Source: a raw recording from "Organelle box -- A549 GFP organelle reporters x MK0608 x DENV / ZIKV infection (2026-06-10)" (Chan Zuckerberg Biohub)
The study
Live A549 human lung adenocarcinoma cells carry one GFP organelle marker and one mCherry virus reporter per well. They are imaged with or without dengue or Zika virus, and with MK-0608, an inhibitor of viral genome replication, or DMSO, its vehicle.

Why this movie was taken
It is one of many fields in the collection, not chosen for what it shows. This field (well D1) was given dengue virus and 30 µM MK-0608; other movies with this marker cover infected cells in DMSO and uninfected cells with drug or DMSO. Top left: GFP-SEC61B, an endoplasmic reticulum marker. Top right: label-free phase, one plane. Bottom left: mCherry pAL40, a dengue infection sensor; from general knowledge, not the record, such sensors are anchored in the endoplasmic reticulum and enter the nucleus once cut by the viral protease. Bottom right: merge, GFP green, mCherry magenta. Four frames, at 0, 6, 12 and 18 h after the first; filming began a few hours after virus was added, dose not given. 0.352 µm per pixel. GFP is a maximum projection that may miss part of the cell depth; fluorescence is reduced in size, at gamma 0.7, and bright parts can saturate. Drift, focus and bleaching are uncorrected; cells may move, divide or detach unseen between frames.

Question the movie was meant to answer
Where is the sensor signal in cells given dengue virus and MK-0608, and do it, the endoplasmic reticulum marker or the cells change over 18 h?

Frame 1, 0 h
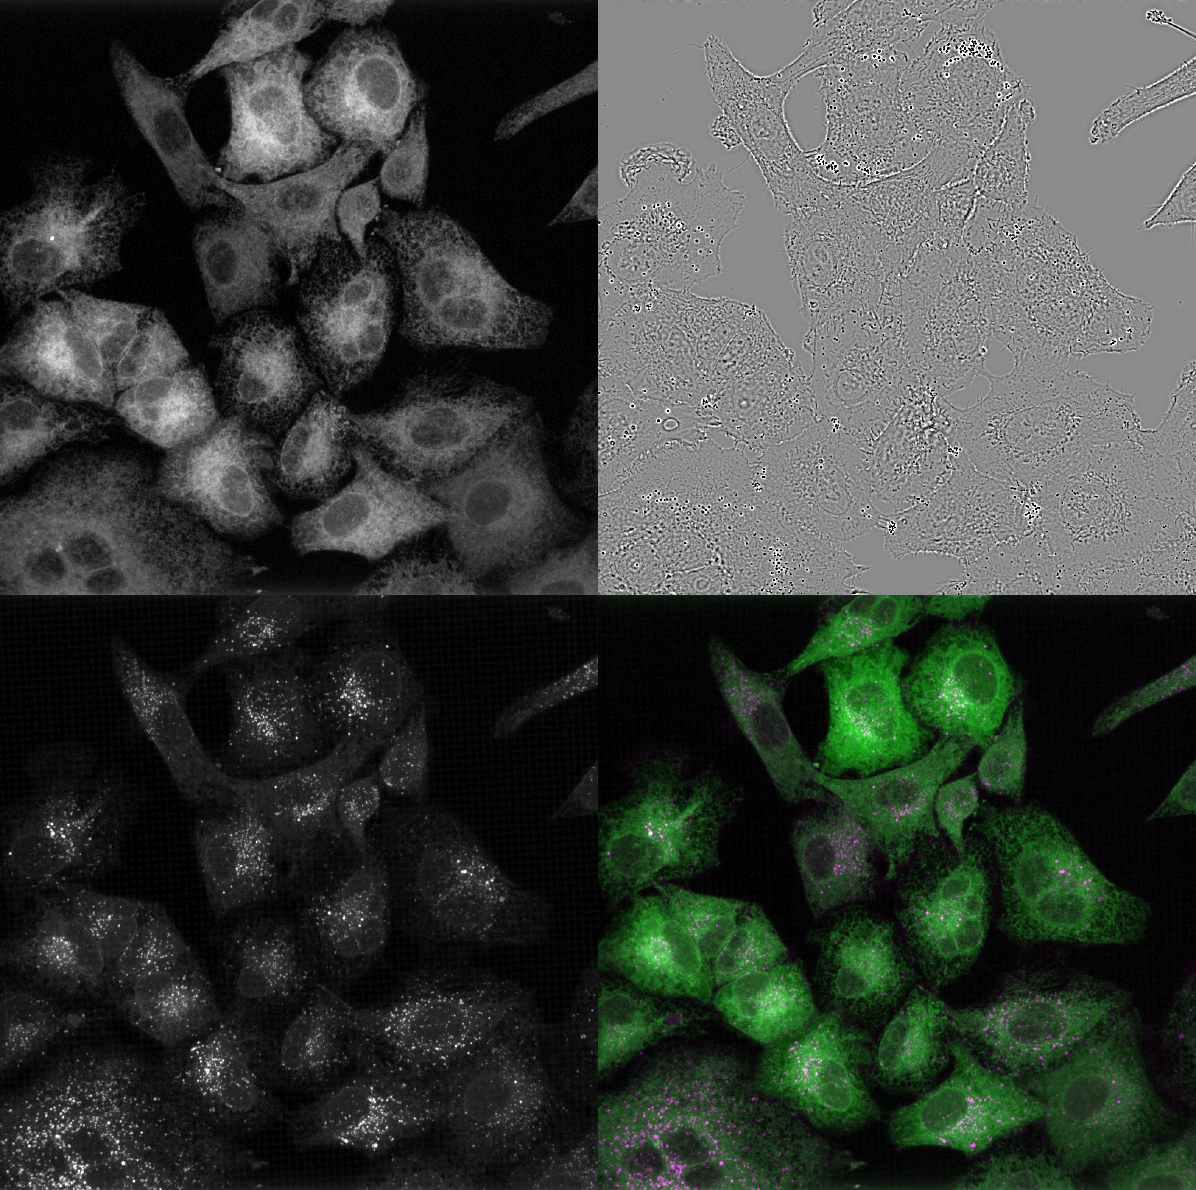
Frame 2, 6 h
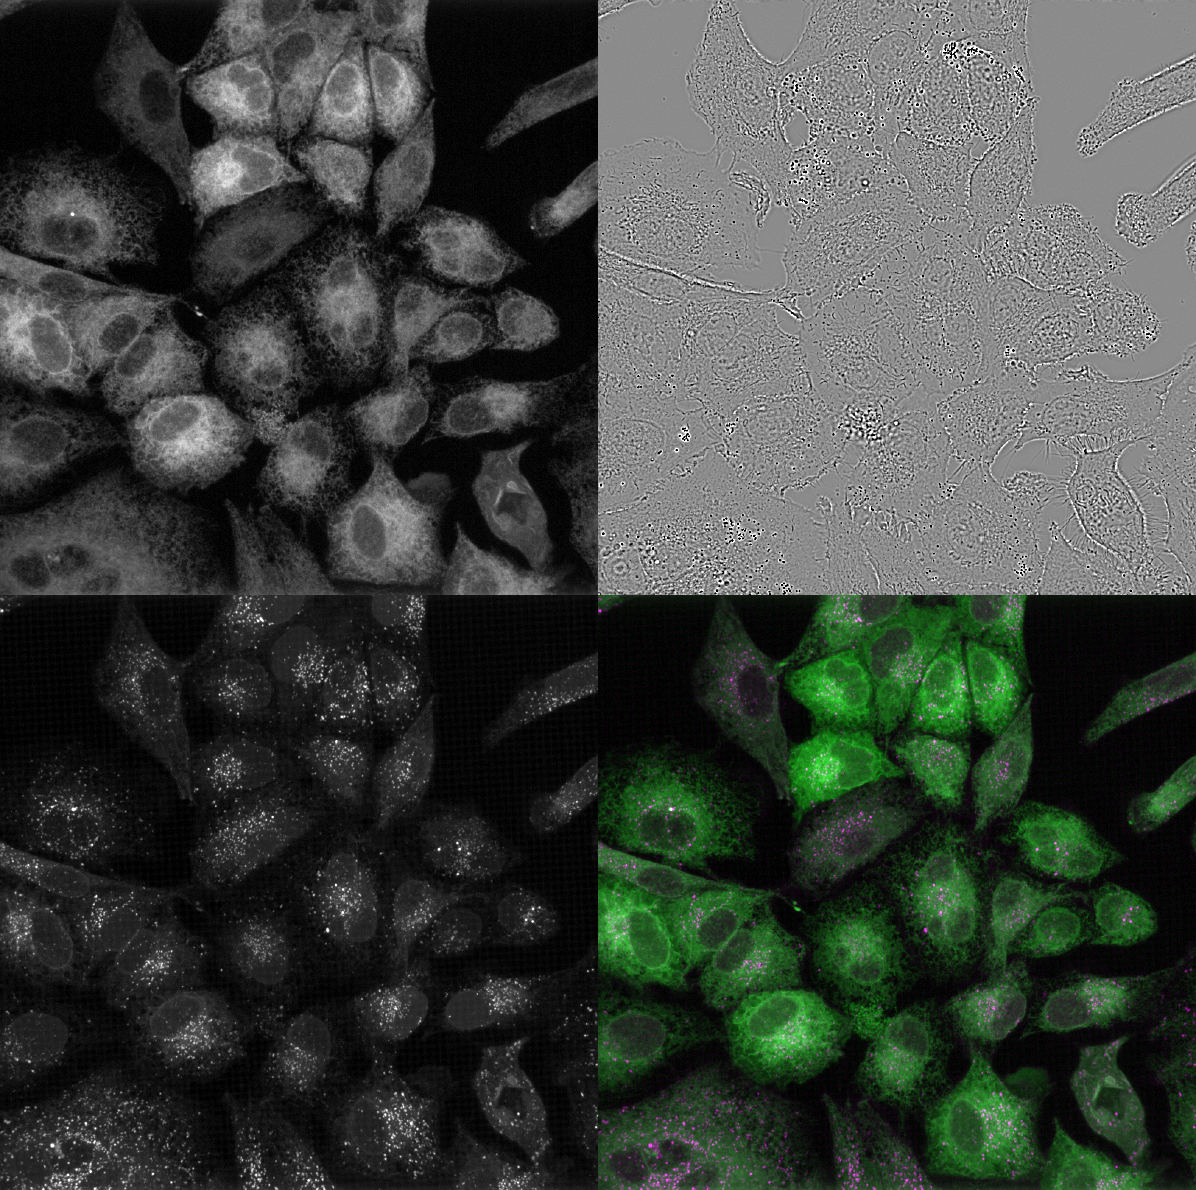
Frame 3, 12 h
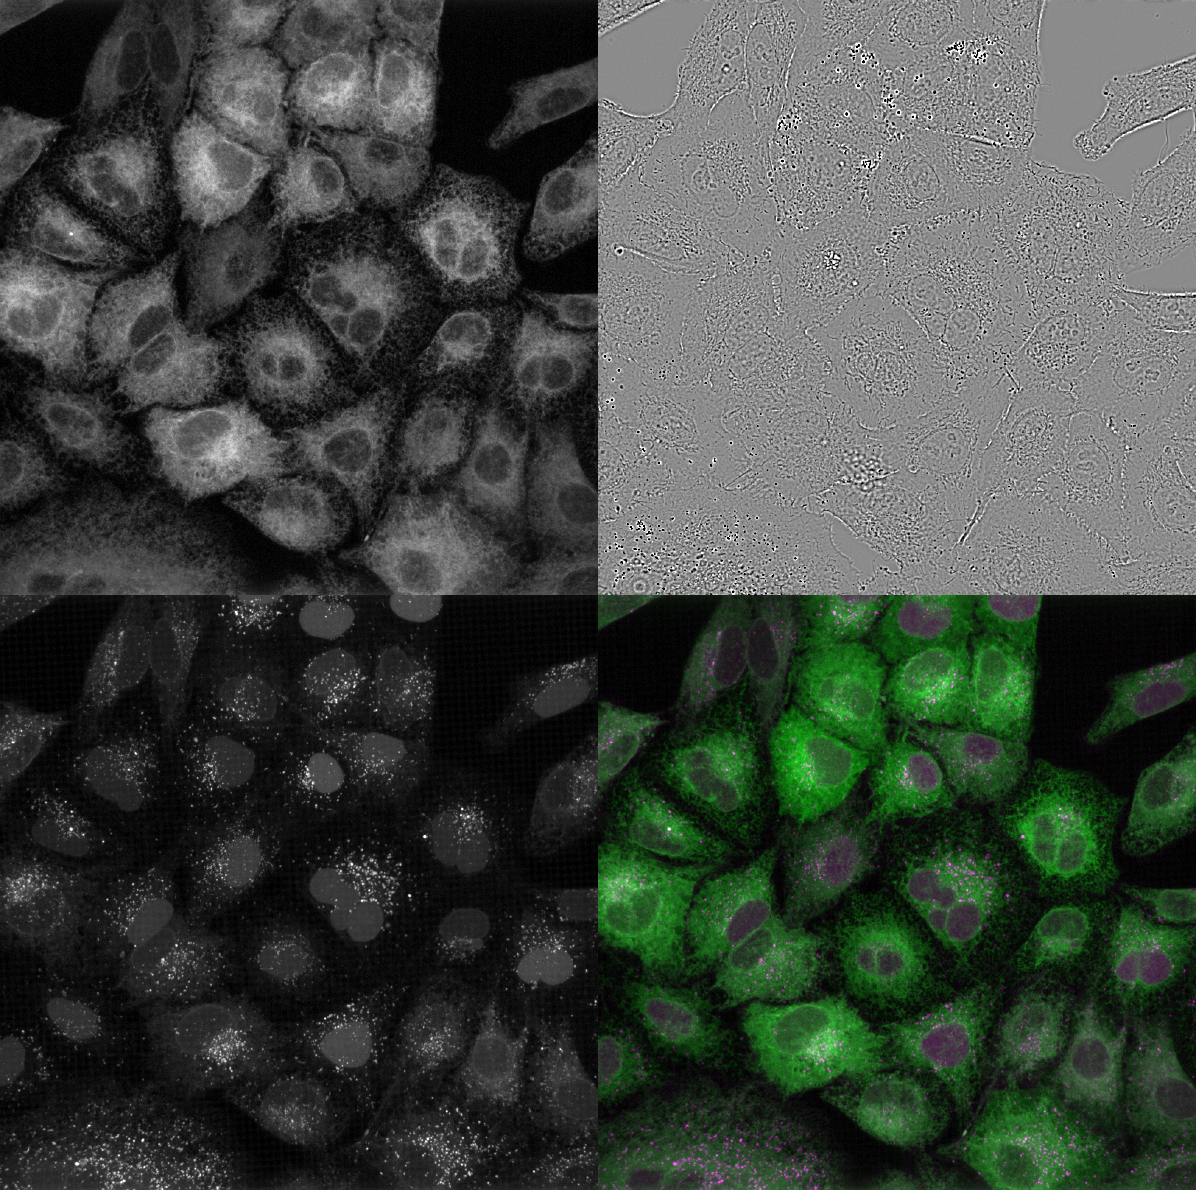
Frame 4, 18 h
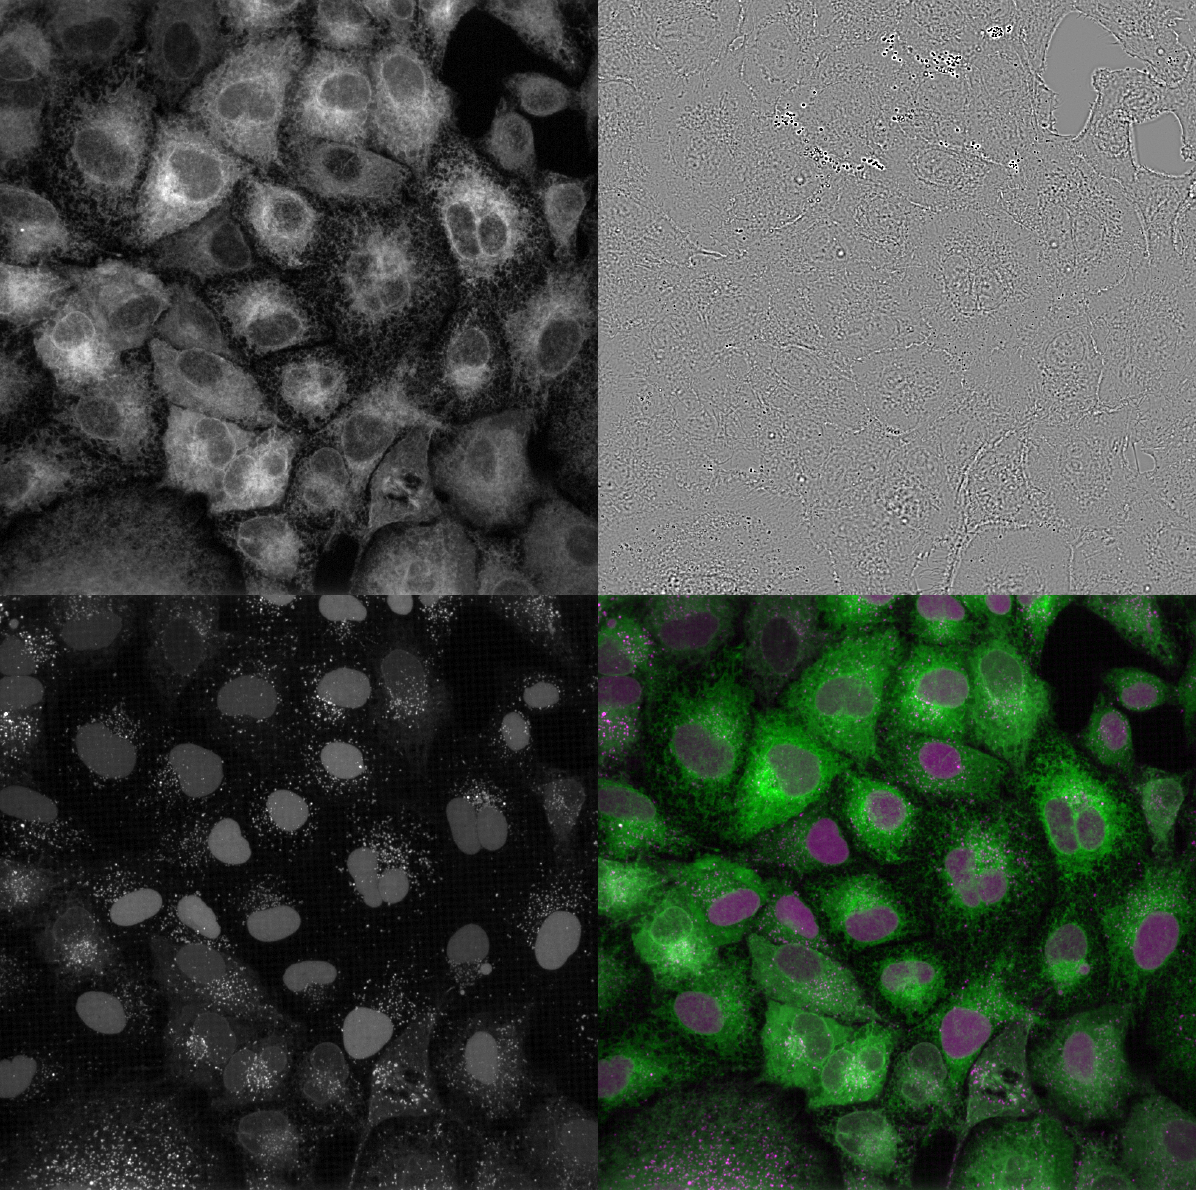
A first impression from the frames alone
Sensor release is separated from large-scale ER condensation. Seen: SEC61B mostly keeps nuclear rims, perinuclear sheets and lacy periphery around sensor-bright nuclei. Per the notes, many infected DMSO cells form a bright juxtanuclear SEC61B mass by 12 to 18 h. Inference: cleavage may need only a little protease, whereas ER remodelling may need abundant NS4A/NS4B or active genome copying. Alternatively, these cells are simply at an earlier stage.

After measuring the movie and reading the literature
Infection sensor fires, but ER clumps less
In one well of dengue-infected cells given the replication inhibitor MK-0608, the infection sensor still reached the nucleus about six hours late, yet far fewer cells showed the dense clump of endoplasmic reticulum beside the nucleus than untreated infected cells with a similar sensor signal (2 of 28 against 18 of 28).

First, what is missing: the drug-only field was not opened, filming stops at 18 h, each arm is one well, and no viral protein or RNA is measured. The cause is therefore untested.

Dengue rebuilds the endoplasmic reticulum (ER). In vehicle-treated infected cells SEC61B gathers into a bright compact mass beside the nucleus, in a few cells at 6 h and many by 12-18 h. With MK-0608, nuclei light up with the protease sensor but the mass is rare. In shuffled crops matched on sensor ratio I called dense masses in 2 of 28 drug cells and 18 of 28 vehicle cells; I had seen the fields first. Sensor release is delayed, not prevented: nuclei with a ratio above 8 number 64 at 12 h in two vehicle fields, and 9 at 12 h then 58 at 18 h in three drug fields. It is not fully equal: median ratio at 18 h is 9-13 with drug, 16-20 without.

Compactness at matched ratio is 2.19 vs 3.64 (54 and 84 nuclei). Pair matching gives 1.97 vs 3.22 in the main field and 1.85 vs 3.20 in D1_15. Against this, D1_13 shows no difference (3.03 vs 3.15), nor does the low-sensor range (ratio 4-8, 2.05 vs 2.11), and large-object area does not separate the arms at ratio 12-18. The separation is real but incomplete.

The simplest account is threshold (inference): cleavage is catalytic and its product accumulates, whereas the mass needs more viral membrane protein. The drug's flavivirus EC50 is 5-15 µM, so partial escape at 30 µM is plausible. Pure delay fits less well, as drug cells at 18 h are near vehicle cells at 12 h in sensor ratio but less compact (2.00 vs 3.58); yet the ratio may level off, and later condensation is open. A strict need for genome copying is disfavoured by published work: NS1-4B clusters ER and NS1-5 makes vesicle packets without replication.

Could the display have made it? A maximum projection favours tall cells, and height was not measured; both arms share processing, and saturation understates the gap.

The record has no result or paper. Nearest known is PMC10754076, with the ER mass, its synchrony with viral RNA and its loss under two drugs; PMC9640912 couples reporter and ER signal. Left as new is the comparison at similar sensor level under a polymerase inhibitor, in three fields of one well. Decisive tests: filming to 48 h, drug-only and replicate wells, NS3/NS4B staining.

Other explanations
1. Earlier stage only, with normal condensation after 18 h (about 23%; overlaps with the best explanation). For: D1_13 has crescents (lenient 4/8), final N/C is lower with drug, N/C may level off and hide a lag, no later frames. Against: drug 18 h is near DMSO 12 h in N/C (11.9 vs 13.6, p=0.08) but not compactness (2.00 vs 3.58); linked cells sensor-positive 6 h earlier end at 1.98 (n=10 drug) vs 3.65 (n=8 DMSO), few links and almost none from the main field.
2. Condensation needs genome copying itself (about 4%). Against: NS1-4B clusters ER and NS1-5 induces vesicle packets without replication. Not tested here.
3. Drug effect on host ER, cell density or a well difference (about 5%). Matching median GFP keeps the effect in 2 of 3 fields; drug-only field not opened, so open.
4. Measurement or projection artefact (about 3%). A maximum projection favours tall, rounded cells and lays ER over the nucleus, so cell height could shift the peak/nuclear ratio; height was not measured. Both arms share the processing and contrast, the masses are plain by eye, and saturation (up to 0.64% of pixels, DMSO) would understate the difference.
5. Sensor leakage without virus: not seen in the uninfected DMSO field from 6 h on; untested with drug.

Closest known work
Nearest: PMC10754076 (opened, passages): Zika, and dengue in a supplement, concentrate host ER into a perinuclear main replication compartment, synchronous with viral RNA; NS1-4B alone suffices for ER clustering; bortezomib and a fatty acid synthase inhibitor reduce it. Same: the mass, and its loss under drugs that cut replication. Differs: no protease sensor and no polymerase inhibitor in the passages read. Left as new: fewer masses at similar protease-sensor level under a polymerase inhibitor, in live cells.
PMC9640912 (opened, passages): live ER plus cleavable nuclear reporter in dengue; nuclear signal correlates with perinuclear ER signal. No inhibitor in the passages read.
PMC12336820 (opened, passages): live cleavage kinetics depend on site; no ER masses or polymerase inhibitor found in those passages.
PMC11271582 (opened, passages): JNJ-A07 blocks vesicle packets with virtually no effect on polyprotein cleavage, so the two can be separated; NS4B drug, electron microscopy, expression system.
PMC8540793 (opened, passages): replication-independent organelle induction; VCP inhibitors cut packets with NS3 unchanged.
PMC4862633 (opened, passages): same compound; flavivirus EC50 5-15 µM; no ER imaging in those passages.
PMC6508626 (opened, passages): NS1-NS4A-2K-4B interaction needed for RNA replication, not for the replication organelle.

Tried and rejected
Area of the largest object above 2.5x the ring's 40th percentile was noisy and inflated by gaps; it shows a weak difference at N/C 8-18 (245 vs 347, p=0.02) and none at 12-18. Ring compactness is raised by dim neighbours or gaps; that this explains D1_13 was not tested. Frame-to-frame linking recovered 0-9 drug cells per interval, so it is only supportive. Segmentation includes some false or fragmentary nuclei and misses some touching ones; non-uniform ones were filtered. Uninfected nuclei are rarely segmented, so that arm is judged mainly by eye. A log-linear fit gave drug factors of 0.83 for compactness, 0.81 for asymmetry and 0.61 for peak/nuclear GFP: the size of the effect depends on the measure. The central multinucleate cell was judged by eye only.

